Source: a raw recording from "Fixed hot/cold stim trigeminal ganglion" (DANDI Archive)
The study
Larval zebrafish with a nuclear calcium indicator in their neurons are imaged by two-photon microscopy while flowing water is warmed and cooled in a fixed sequence, to ask how neurons of the trigeminal ganglion (somatosensory neurons of the head) respond to heat and cold. The dataset description also names the lateral hypothalamus.

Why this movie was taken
It is one of several planes from this fish, each with its own run; it was not chosen for what it shows and may be uneventful. Larva 6 days post fertilisation, nac -/-; Elavl3-H2B:GCaMP6s, whose neuronal nuclei brighten as calcium rises. The file name says 'vglut', possibly an unlisted second label. Single panel, one plane aimed at the trigeminal ganglion; neighbouring brain and ganglia may be included, and no structure is labelled. 0-1073 s, 198 frames, each averaging 13 raw frames (5.4 s), so brief events are blurred; 0.434 µm pixels, lightly smoothed, fixed contrast, no motion or bleaching correction. Shifts sideways or in depth can mimic activity. Water: about 25 °C at start, 19 at 81 s, 25 at 110 s, 30.5 at 168 s, 33.7 at 229 s, about 32 until 326 s, 19 to 18 over 418-501 s, 25 over 549-629 s, 32 over 668-736 s, 24 at 875 s, 18 at 973 s, 28.6 at 1026 s, 25.8 at 1054 s, 31 at end.

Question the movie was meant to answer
Does fluorescence of any nuclei change with water temperature, where and when, and can this be told apart from tissue movement?

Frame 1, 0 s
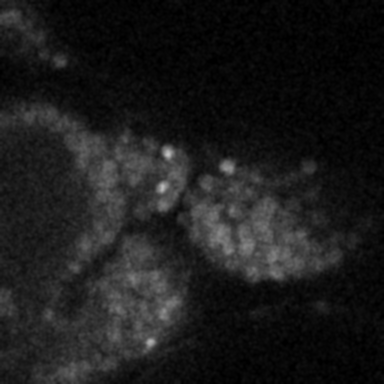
The compact, oval cluster of nuclei lying outside the brain is probably the trigeminal ganglion, which holds the cell bodies of the somatosensory neurons of the head. Each neuron normally sends one branch to the skin, where temperature-sensitive channels depolarise it, and another into the hindbrain. In zebrafish, TRPV1 is known to contribute to heat sensing; the route for cold is less settled. Spiking opens voltage-gated calcium channels, and calcium reaching the nucleus brightens H2B-GCaMP6s, a slow report that lags the spikes by up to seconds. The cell layers bordering a dim, nucleus-poor area are probably brain neurons around neuropil, and the other clusters may be brain or neighbouring ganglia.

The experiment asks which neurons respond to warming, cooling or both, and whether they follow absolute temperature or its change.

At about 25 °C, before the first cooling, most ganglion neurons show a moderate, fairly even glow, consistent with low resting calcium. A few nuclei stand out, including one at the ganglion's edge, two in the adjacent small cluster and one in the cluster below. They could be spontaneously active, rich in indicator or unhealthy; one frame cannot say. A real response should change individual nuclei while their neighbours stay in place and in focus.

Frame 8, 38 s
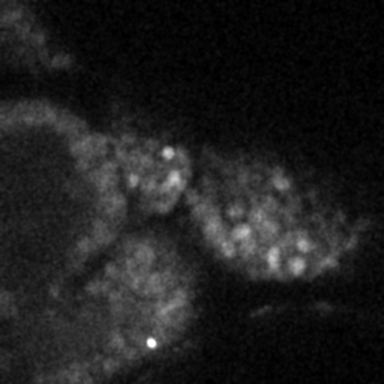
Several ganglion neurons fire together at the end of this interval. One nucleus near the outer edge brightens at 33 s, then a central nucleus and at least three in the lower part of the ganglion by 38 s, and the ganglion as a whole glows about 14% brighter. The clusters beside it keep their brightness and texture and the ganglion's outline barely changes, so a calcium rise explains this better than movement. Sensory neurons in this ganglion are not known to excite each other strongly, so near-simultaneous onset across many cells suggests a shared stimulus. The water has only just begun to cool, to about 23.5 °C, so cold is possible, but a change in flow, a touch or the larva's own movement could also drive them. Two nuclei in the small neighbouring cluster also brighten, so the event may not be confined to the ganglion.

Earlier, one edge neuron blazes at 5 and 11 s, keeps about a fifth of that extra signal at 16 s and is dark by 22 s. It is not the edge nucleus that stood out at 0 s. The tissue settles mainly between 0 and 5 s, before this neuron fades, so its loss probably reflects falling calcium after a spontaneous burst. The brilliant nucleus in the lower cluster stays bright after 5 s, so its signal is not tied to the later event.

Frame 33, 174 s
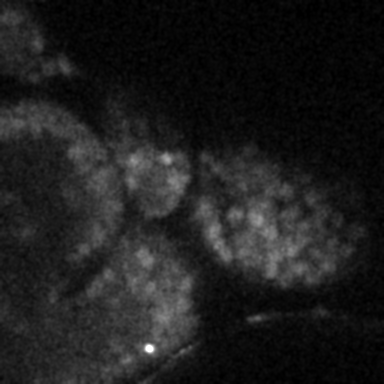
Falling temperature probably recruits a first few ganglion neurons, and rewarming then sets off a burst across the whole ganglion. The lower neurons active at 38 s have lost their excess signal by 60 s, when two adjoining nuclei at the outer edge shine strongly instead. They peak at about 65 s, in water near 21 °C, and are dim but recognisable at 82 s, so falling calcium explains their fading better than loss from the plane. Firing while water cools toward 19 °C and stopping around the coldest point would suit adapting cold-sensitive neurons; one cooling cannot rule out spontaneous firing. Two neurons at the ganglion's far tip glow weakly over the same period.

As water warms through about 28.5 °C at 158 s, the lower-edge neurons and a central one fire together and the whole ganglion brightens by about 17%, while the clusters beside it do not. The burst is mostly over by 163-169 s. The tissue jitters in the frame after it, so movement by the larva may be its cause or its consequence.

In the small cluster, two nuclei fade through the cooling, to less than half by 82 s. One recovers within about 25 s of rewarming and the other only slowly, as warmth-driven neurons might behave. Others flare independently, including at 120-125 and 147-153 s, probably through ongoing activity.

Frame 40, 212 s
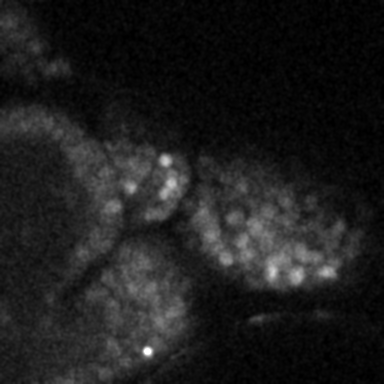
The lower-edge ganglion neurons fire two more bursts, the second as the water warms steeply. Two nuclei at the lower edge brighten sharply at 191 s, fade through 202 s and are near baseline at 207 s, while their neighbours barely move. They rise fast and decay over roughly 10 s, as real calcium transients would after bursts of spikes. The water is then dipping slightly, from 30.5 to about 29 °C, so rising temperature does not trigger this one directly.

At 212 s, as water passes about 32 °C on its way to 33.7 °C, the same two neurons fire again with two more beside them, and the whole ganglion glows about 15% brighter. The lower cluster keeps its brightness and texture, so broad, weak activation of the ganglion explains the change better than a depth shift. Recruitment by heat, perhaps through TRPV1, is possible, but touch or a startle-like movement could also drive them, and the group was active at 38 s, before any heating.

In the small cluster, two nuclei brighten steadily by about half between 174 and 212 s, including one that faded in the first cooling. A gradual rise that follows the water suggests neurons whose firing increases with warmth.

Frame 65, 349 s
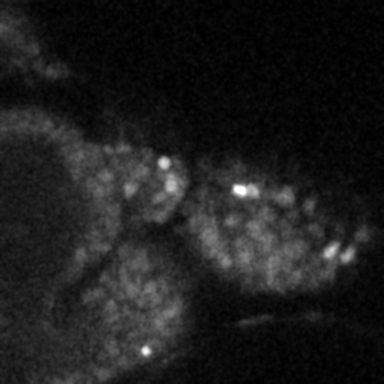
Different ganglion neurons are active at different phases of the temperature sequence. The lower-edge neurons are quiet at 234 s, just after the 33.7 °C peak. Two fire at 245 s, then all four at 256 s, their strongest burst yet, as the whole ganglion brightens by about 23%. They are quiet again by 267 s although the water stays near 32 °C. These intermittent joint bursts do not track absolute temperature, so heat alone does not sustain them; touch, or movement provoked by heat, could drive them together.

A neuron at the opposite edge brightens at 245 s and intensifies through 327 s, which could be slow, sustained warmth-evoked firing. It stays bright at 349 s, however, so spontaneous activity, calcium overload or drift into the plane remain possible. The cell touching it flashes briefly at 310 s.

As the water begins to cool, from 31.4 °C at 326 s, two neurons at the ganglion's far tip brighten from 332 s and keep rising through 349 s, when the edge neuron's neighbour is bright too. The tip pair also glowed weakly during the first cooling, but is not the outer-edge pair that fired strongly then. Onset so close to the turn, in water still above 28 °C, favours sensing of falling temperature over sensing of absolute cold.

In the small cluster, two nuclei stay bright throughout the warm plateau, consistent with tonic warmth-driven firing.

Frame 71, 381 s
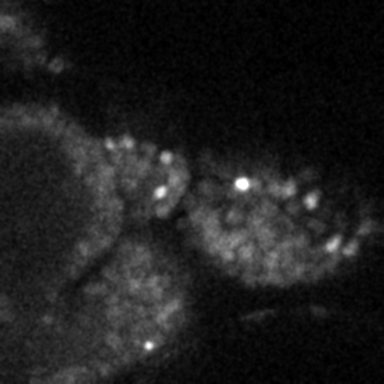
Several ganglion neurons probably respond in staggered fashion to falling temperature, as expected if cold-sensitive cells differ in threshold and adaptation. The far-tip pair peaks at 354 s, dims by 365 s, then stays moderately bright. The neighbour of the persistently bright edge neuron rises to a peak around 359-365 s and is nearly dark by 381 s. Another edge neuron, closer to the tip, brightens at 365 s, in water near 26 °C, and stays bright. Because touching nuclei diverge while the ganglion only drifts slightly, calcium changes explain this better than movement. The lower-edge group shows no comparable burst, so it is not driven together here.

The brightest edge neuron remains intense well into the cooling, weakening the sustained-warmth reading suggested earlier; ongoing firing or calcium overload fits better.

In the small cluster, the two nuclei that stayed bright through the warm plateau now fade, one by nearly half between 354 and 381 s, as warmth-driven neurons would when the water cools. A border nucleus flares at 354-365 s and fades gradually, while another brightens from 370 s; these may be cold responses or ongoing activity.

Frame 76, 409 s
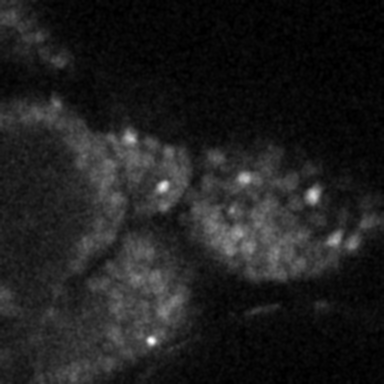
The longest-active edge neuron is probably winding down as the water nears its coldest point: it stays intense through 392 s, then fades by 403 s to a modest glow that persists at 409 s. This weakens the earlier calcium-overload idea and reopens warmth-driven firing that ends on cooling, though the decline comes late and the slow nuclear indicator explains only part of the delay.

Its immediate neighbour, nearly dark at 381 s, flares again at 398-403 s and fades by 409 s. Two neurons farther along the edge brighten together at 387-392 s and then dim. Such brief, staggered bursts fit neurons sensitive to falling temperature, but spontaneous firing could also produce them. The neuron nearer the tip and the far-tip pair remain active.

In the small cluster, both nuclei that were bright in warm water keep fading, one losing nearly half its brightness here. Two others become bright in the cold, one near the brain border and one more central. Opposite changes among close neighbours favour warm- and cold-driven activity over a simple depth shift.

The tissue drifts together, and faint nuclei appear at the ganglion's edge, so a depth shift may contribute to some dimming. It cannot easily explain one neuron brightening while the cell touching it fades.

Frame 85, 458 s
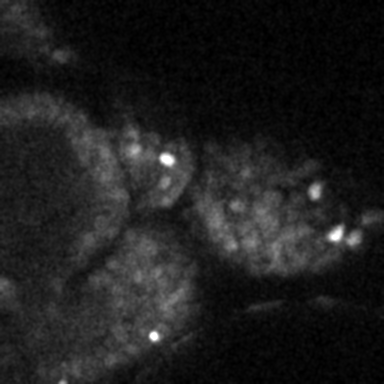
A few ganglion neurons keep firing through the cold plateau (19 to 18 °C), as tonic cold-sensing cells would. The edge neuron nearer the tip, bright since 365 s, stays bright throughout, and the far-tip pair remains active. By 458 s the inner cell of that pair brightens sharply while its touching partner changes much less, which favours a new burst of spikes over movement. With temperature nearly steady, a response to falling temperature alone no longer explains these cells, though spontaneous firing could; rewarming will test this. Most other ganglion neurons show no clear response.

The edge neuron still glowing at 409 s fades into the background by 441 s. Faint nuclei around it also blur, so a depth shift may contribute.

The small cluster shows two kinds of behaviour. The two nuclei that were bright in warm water sink to their lowest levels so far, as warmth-driven neurons should. Of those that brightened in the cold, the central one dims from 436 s and the one near the brain border fades to half by 458 s, so their response would have to adapt. Others flare briefly, at 430-441 s and from 452 s, probably through ongoing activity. The brilliant nucleus in the lower cluster is unchanged, so its signal appears unrelated to temperature.

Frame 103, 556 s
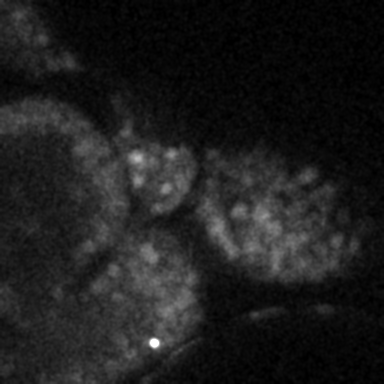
Rewarming probably silences the sustained cold-active ganglion neuron, and almost at once. The edge neuron that has been bright since 365 s is still intense through 496 s, at 18 °C. It falls to about a third by 507 s, when the water has warmed by less than 1 °C, and is lost in the background by 517-523 s. Such an early fall suggests that the turn to warming itself quiets the cell, rather than the return to a particular temperature. Its surroundings hold position, so falling calcium explains this better than movement.

The neuron that was longest active earlier fires again: faint at 458 s, it is bright from 474 to 507 s, weak at 517 s and soon near background. It has now fired in warmth, during cooling and on the cold plateau, so it has no fixed threshold; intermittent intrinsic firing fits at least as well as cold sensing. It outlasts its neighbour by about 10 s.

The far-tip pair weakens earlier, with its inner cell declining from 468 s while the water is still cold, suggesting adaptation.

Return to 25 °C recruits no comparably bright ganglion neurons. In the small cluster, one nucleus that dimmed in the cold brightens about threefold between 507 and 556 s, again following warmth, while others flare independently. Central ganglion nuclei sharpen by 539-556 s as the tissue drifts, probably a depth shift.

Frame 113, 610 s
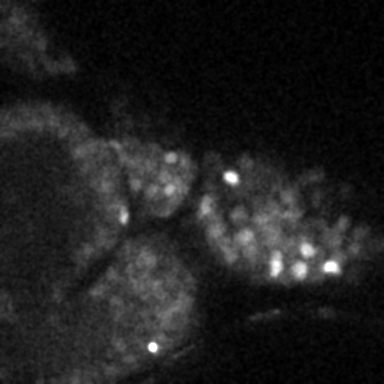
Some ganglion neurons become strongly active while the water is held near 25 °C, so neither warming nor cooling readily explains them. By 583 s two neurons light up at the ganglion margin near the small cluster. One has almost faded by 599 s, while its neighbour stays intense through 610 s. Both lie closer to the margin than the pair active during the earlier warm phase and cooling, so they are probably different cells. Firing in steady water favours intrinsic activity or another stimulus over temperature sensing.

The lower-edge neurons, quiet through 599 s, begin to brighten at 605 s and fire together at 610 s, at least four strongly. The ganglion as a whole brightens by about a third, its largest rise so far, while the lower cluster keeps its brightness and texture. A shared drive to much of the ganglion therefore explains the change in texture better than a depth shift. Because water temperature is steady, this burst argues against a purely heat-driven group: touch, flow or the larva's own movement are the likelier triggers.

A brain-border nucleus also brightens at 583 s and persists, while two small-cluster nuclei flare at 583-588 s and fade, so activity may extend beyond the ganglion.

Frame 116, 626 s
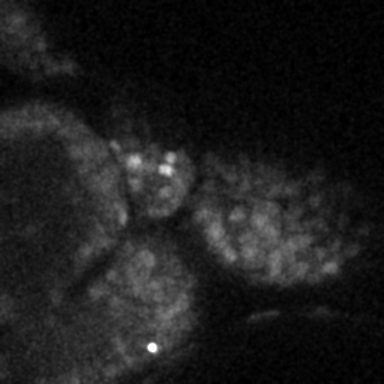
The lower-edge neurons' joint burst ends almost at once. By 615 s they have lost roughly three quarters or more of their extra signal, and they stay recognisable in place but dim. Such a fall within one 5.4 s frame is near what the nuclear indicator allows, since H2B-GCaMP6s decays in about 3.5-4.1 s (PMC8154985), so the volley of spikes was brief and calcium cleared quickly. The ganglion's overall glow returns with it while the lower cluster does not change, so falling calcium explains the reversal better than a depth shift. A short, shared stimulus such as a touch, a change in flow or a movement of the larva fits best.

The margin neuron ends separately: intense at 615 s, dim in place at 621 s and lost in the background by 626 s. It stops firing while water is still near 25 °C, which again favours intrinsic activity over temperature sensing.

As the ganglion quiets, a nucleus between the brain and small cluster flares at 615 s and fades, while two small-cluster nuclei brighten from 615 s and stay active. A common trigger with the lower-edge burst is possible, but the small cluster often flares alone.

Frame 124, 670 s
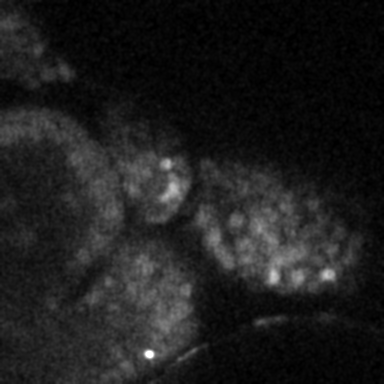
The lower-edge ganglion neurons fire repeated short bursts as the water warms from 25 toward 32 °C. All four blaze at 637 s, when water has reached only about 26.6 °C, and the whole ganglion brightens by about a fifth; a weaker glow remains at 643 s. They fire again at 654-659 s and at 670 s, and are near baseline at 648 and 664 s. Similar repeated bursts accompanied the first warming, so heat may make this group more excitable. Since they also fired in steady 25 °C water, touch-sensitive neurons driven by heat-provoked movements fit at least as well. The 637 s burst fades over two frames, as nuclear calcium should, and the lower cluster does not change with it, so a depth shift is not needed.

No ganglion neuron shows a sustained rise that tracks the warming. In the small cluster, one does: a nucleus on the ganglion-facing side is steady until 643 s, then doubles by 670 s. Apparently the same cell was bright throughout the first warm phase and dim in the cold, so it is probably warmth-driven. Two other small-cluster nuclei that were bright at 626 s fade by 637 s, as part of its ongoing turn-taking.

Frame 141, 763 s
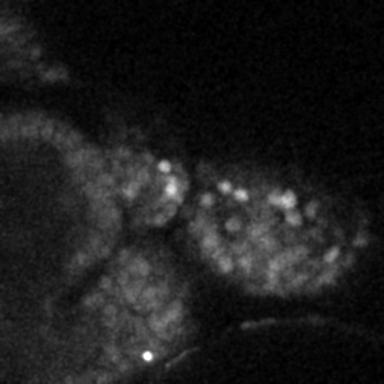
Falling temperature is probably recruiting a set of ganglion neurons. By 763 s, with water down from 32 to about 30 °C, two neurons along the edge opposite the lower group and at least three farther along it shine strongly. None was comparably bright at 746 s, while central and brain-facing neighbours hold position, so a calcium rise explains this better than movement. The same edge was active in both earlier coolings, strengthening the case for cold sensing. In water still this warm, these cells would be detecting the drop rather than absolute cold.

One of the first two is not strictly cooling-driven: it flares at 719 s in steady warmth and is dim by 730 s. The edge neuron nearer the tip also brightens modestly from about 700 to 735 s, before cooling, and another nucleus on the brain-facing side appears at 703-713 s, so slow drift may contribute to these two.

The lower-edge neurons keep bursting through the steady 32 °C plateau, at about 675, 692, 708, 724 and 741 s, roughly every 16 s, and stop as cooling begins. Heat therefore seems to favour their firing here, whether directly or through rhythmic movement or flow, although the first warm plateau did not sustain it.

In the small cluster, the nucleus that rose with the warming stays bright throughout, consistent with tonic warmth-driven firing, while another flares briefly at 703 and 735 s.

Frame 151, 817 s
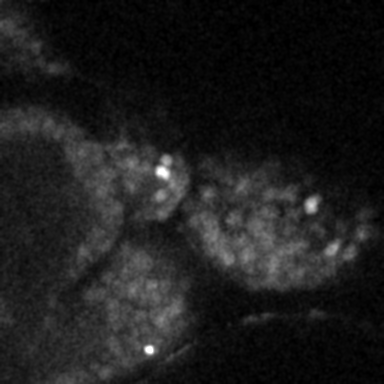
The cooling-recruited ganglion neurons hand over activity, most firing briefly while at least one fires on. The edge neuron nearest the small cluster peaks at 773 s; the one beside it is intense from 779 to 790 s, when its partner is already dark. The group farther along dips at 773 s and then fires its strongest burst at 784-790 s. All are back to a modest level or near baseline by 801 s. Nearby central nuclei remain recognisable in place, so falling calcium explains this better than movement, though jitter streaks the 790 s frame.

Water is still cooling, from about 30 to 26 °C, so these cells may adapt or respond only over a limited temperature range. The edge neuron nearer the tip, modestly bright before, rises from 784 s and stays intense through 817 s. It is the cell active from 365 to 490 s, and this recurrence strengthens the case for sustained cold sensing. Far-tip neurons also rise and remain active.

The lower-edge group stays quiet. In the small cluster, the nucleus that was bright on the warm plateau dims from 773 s, in step with the cooling. A border nucleus flares at 773-784 s, as it did early in the previous long cooling, and another flares at 817 s, probably continuing the cluster's ongoing activity.

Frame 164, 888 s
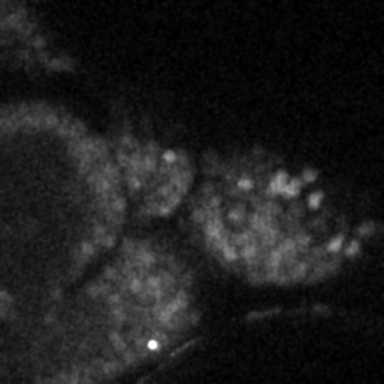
The cooling-sensitive ganglion neurons fire a second time as the water slips from about 26 to 23 °C. Along the edge opposite the lower group, the touching neurons that fired together around 784 s flash at 855 s, dim, and brighten again from 877 to 888 s, joined by one just outside them. Toward the small cluster, one neuron is unremarkable at 860 s, brilliant at 866-877 s and fading by 888 s. It too is a cell from the 763-790 s wave. Because the same cells repeat, they probably fire in intermittent bursts while water cools; there is no need to suppose a separate set with a lower threshold. Central nuclei stay recognisable in place and the first neuron fades while the others rise, so movement alone is unlikely, though slight drift may help reveal the outer cell.

The edge neuron nearer the tip dims around 839 s, when cooling slows, but stays active throughout, so its sustained firing is not constant. The far-tip pair also dims and then recovers, and the lower-edge group stays quiet.

In the small cluster, the 817 s flare is gone by 828 s while other nuclei fluctuate. The nucleus that was bright on the warm plateau stays low, as expected of a warmth-driven cell.

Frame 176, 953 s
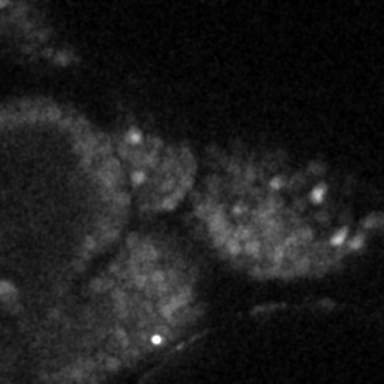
The ganglion's cold response narrows from a brief wave to a few sustained cells as the water cools to about 19 °C by 926 s and then levels off. The touching neurons bright at 888 s have mostly faded by 910 s, while the water is still cooling, so these cells probably adapt or respond over a limited range. One member of that group fires on, bright from 915 to 937 s before sinking to a modest glow once the temperature steadies. Neurons toward the small cluster are lost by 915 s.

The edge neuron nearer the tip, by contrast, stays bright throughout, and the far-tip pair persists, with its inner cell strengthening by 953 s much as it did near 458 s in the first long cold period. That repeat supports tonic cold sensing. The tissue drifts slightly, but neighbours diverge in brightness, so movement alone is unlikely.

The small cluster again divides by temperature. A nucleus near the brain border brightens from 899 s and keeps rising through 953 s, as it did in the earlier long cold period, while one that is bright in warm water falls to about a third. Others keep taking turns: several flare at 899-915 s and a brain-facing one peaks at 920-931 s and fades, probably through ongoing activity that cooling may modulate.

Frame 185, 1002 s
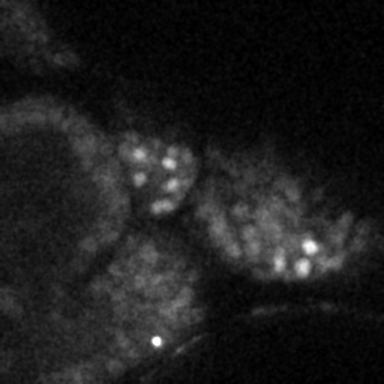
Rewarming again silences the ganglion's sustained cold-active neuron. The edge neuron nearer the tip stays bright through 975 s, around the coldest point, is weaker at 980 s, dim but in place at 986 s and lost in the background by 991 s, while its surroundings barely move. As at 501-523 s, the fall begins before the water has warmed by more than about 1 °C, good evidence that the cell senses cold and is quieted by warming. The far-tip pair's inner cell weakens from 964 s, then fades with the rewarming.

In the small cluster, the border nucleus that brightened in the cold peaks at 970 s and fades to its resting level by 1002 s, while a nucleus that was dim in the cold begins to recover.

At 1002 s, while the water passes 26 °C, three lower-edge neurons fire strongly together after being unremarkable at 991 s, and the ganglion as a whole glows about a fifth brighter. Bursts have now accompanied all three warmings above 25 °C, but this group has also fired in steady 25 °C water, so heat-provoked movement or touch remains as likely as heat sensing. The lower cluster stays unchanged, so a depth shift is not needed. Several small-cluster nuclei are bright too; some were already so at 997 s, before the burst, so a shared trigger is only partly supported.

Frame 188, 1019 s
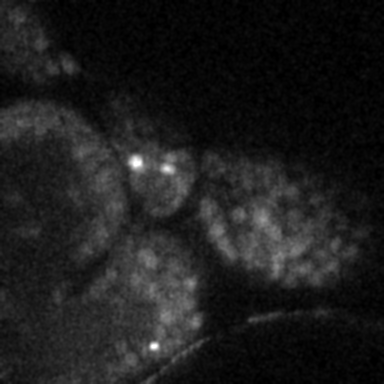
The lower-edge neurons' joint burst ends within one 5.4 s frame, so whatever drove it was brief and not the warming itself. All three are near baseline by 1008 s and stay quiet through 1019 s, although the water is still heating toward 28.6 °C. Their fall is as fast as the nuclear indicator allows, or slightly faster, and the ganglion's overall glow fades with it while the lower cluster holds steady. A short shared volley, perhaps from a touch or the larva's own movement, fits better than steady heat sensing.

Most of the small-cluster nuclei that were bright at 1002 s dim in step. Two then diverge: the brain-facing nucleus brightens strongly by 1013 s and stays intense, while the more central one remains bright throughout, probably resuming ongoing activity.

No ganglion neuron shows a clear sustained rise with warming, and the cold-active edge neuron stays silent. The brilliant lower-cluster nucleus shrinks by 1019 s as its neighbours sharpen, which suggests slow depth drift, so modest brightening now is unreliable.

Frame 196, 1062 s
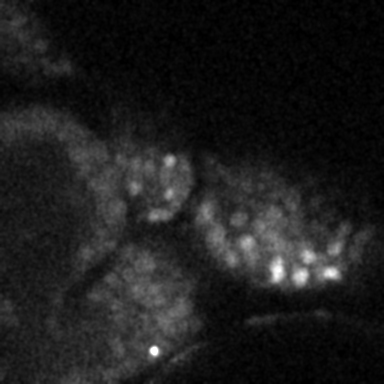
The lower-edge ganglion neurons fire together again, just as the water turns from cooling at 25.8 °C (1054 s) back toward 31 °C. At least three blaze at 1062 s, with weaker neurons just inside the edge, and the whole ganglion brightens by about a quarter. Only the one nearest the tip had begun brightening by 1057 s. The lower cluster changes no more than usual in that frame, so a shared drive to the ganglion fits better than a depth shift. Most of this group's bursts have come in warming or warm water, which strengthens the link to heat, but the burst in steady 25 °C water still favours touch or heat-provoked movement at least as much.

Before this, the mild dip from 28.6 °C wakes a few cold-active neurons. The inner cell of the far-tip pair brightens from 1035-1040 s and persists to the turn, and one of the opposite-edge group flares at 1046-1051 s and is gone by 1057 s. Both fired in earlier coolings, so a drop of only 2-3 °C in fairly warm water seems enough to recruit them, though drift may help reveal them. The sustained edge neuron stays silent.

Small-cluster neurons keep taking turns: the brain-facing one fades by 1046 s, and another flares at 1035-1040 s.

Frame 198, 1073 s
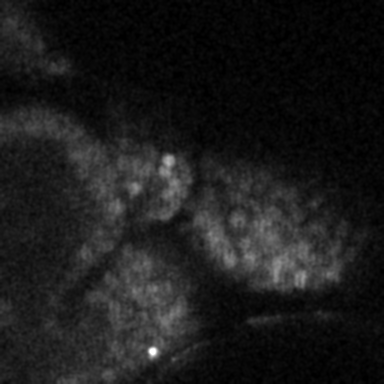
The lower-edge ganglion neurons probably stop bursting while the water is still warming toward 31 °C. All three dim by 1068 s and are only faint at 1073 s; the one nearest the tip, which brightened first, keeps most of its signal at 1068 s. A decline over about 10 s in recognisable cells fits calcium clearing after a brief volley, and argues against steady heat-driven firing. Jitter doubles nuclei at 1073 s, however, so movement exaggerates the last drop. The far-tip neuron woken by the preceding dip also fades, as a cold-active cell should when warming resumes.

In the small cluster, one nucleus stays bright while its neighbour emerges beside it at 1073 s, through activity or the same movement.

Across the run, the best evidence for temperature sensing in the ganglion is the edge neuron that fired through both long cold periods and fell silent within seconds of each rewarming. The far-tip pair and a repeating group along the same edge also fired during cooling. In the small cluster, two nuclei stayed bright in warm water and dim in cold, so some activity does follow warmth. The lower-edge bursts favour warmth but are too brief and irregular to report temperature, and remain entangled with possible movement.

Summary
Trigeminal sensory neurons carry signals from head skin to the hindbrain. Their spikes admit calcium, which brightens nuclear GCaMP6s with a lag. Along one edge of the probable ganglion, neurons fired in staggered bursts as water cooled: two at 60-76 s, more at 332-409 s, and largely the same group at 757-795 and 855-910 s. Most faded before or early in the cold, suggesting adaptation. One edge neuron stayed active from 365 to 500 s and from 784 to 980 s, dimming around 839 s, and fell silent within about 15 s of each rewarming. A far-tip pair was active in both long coolings, and its inner cell also in the last mild one. At the opposite, lower edge, neurons burst together for 5-10 s, often with a 10-35% glow across the whole ganglion: at 158, 191-256, 637-741 (about every 16 s on the plateau), 1002 and 1062 s in warm or warming water, but also at 38 and 610 s without heating. In the small cluster, two nuclei were bright in warmth and dim in cold, and one near the brain border brightened in the cold; most others took turns.

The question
Yes, for a few nuclei. The sustained edge neuron is bright at 381 and 888 s, dark at 626 and 1073 s, and dims in place at 507 and 986 s while its surroundings barely move. Touching nuclei diverge at 354-381 s. In the small cluster two nuclei are about three to four times brighter on both warm plateaus than in both long colds, while neighbours do the opposite or flicker. A nucleus in a similar place follows warmth in two other planes of this larva. Movement is a real risk: the tissue slides by about 9 µm in step with temperature, so depth drift on the same schedule cannot be excluded, but it cannot easily make neighbours change in opposite directions. The lower-edge bursts are probably real activity, because the lower cluster keeps its brightness and texture during them. Ganglion-wide bursts also fall at 158 and 212 s in those two other planes, recorded in separate runs, so heating probably triggers them. Whether heat acts directly or through the larva's movement is unproven.

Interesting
1. The sustained neuron seems to depend on thermal history. It switched on during cooling at about 26 and 29 °C, yet was silent at 25 °C after rewarming, and fell before water had warmed by more than about 1 °C. It may signal cold relative to a recent baseline, with rewarming inhibiting it. The brief first cooling to 19 °C moved it only slightly. Moderately sure, from two cycles in one cell. Test: slow ramps and steps to the same temperature from above and below, with volumetric imaging.

2. Cooling-active neurons lie mainly along one edge and the tip, and the bursting group along the other. This could reflect subtype or skin territory. Moderately sure in this plane only. Test: map all planes across fish, then label TRP-channel subtypes and trace their skin branches.

3. Small-cluster nuclei follow warmth slowly, by about 15-20 s, while the ganglion answers heating with brief bursts. The cluster may pool many sensory inputs into a steady signal of warmth, or sense temperature itself. Fairly unsure, because the cluster is unidentified. Test: silence or ablate the ganglion and repeat the heating.

4. The lower-edge bursts sweep much of the ganglion. Self-generated movement may stimulate touch neurons, and heat may increase movement. Fairly unsure. Test: record tail movement, add a calcium-independent nuclear label, and repeat heating under paralysis.

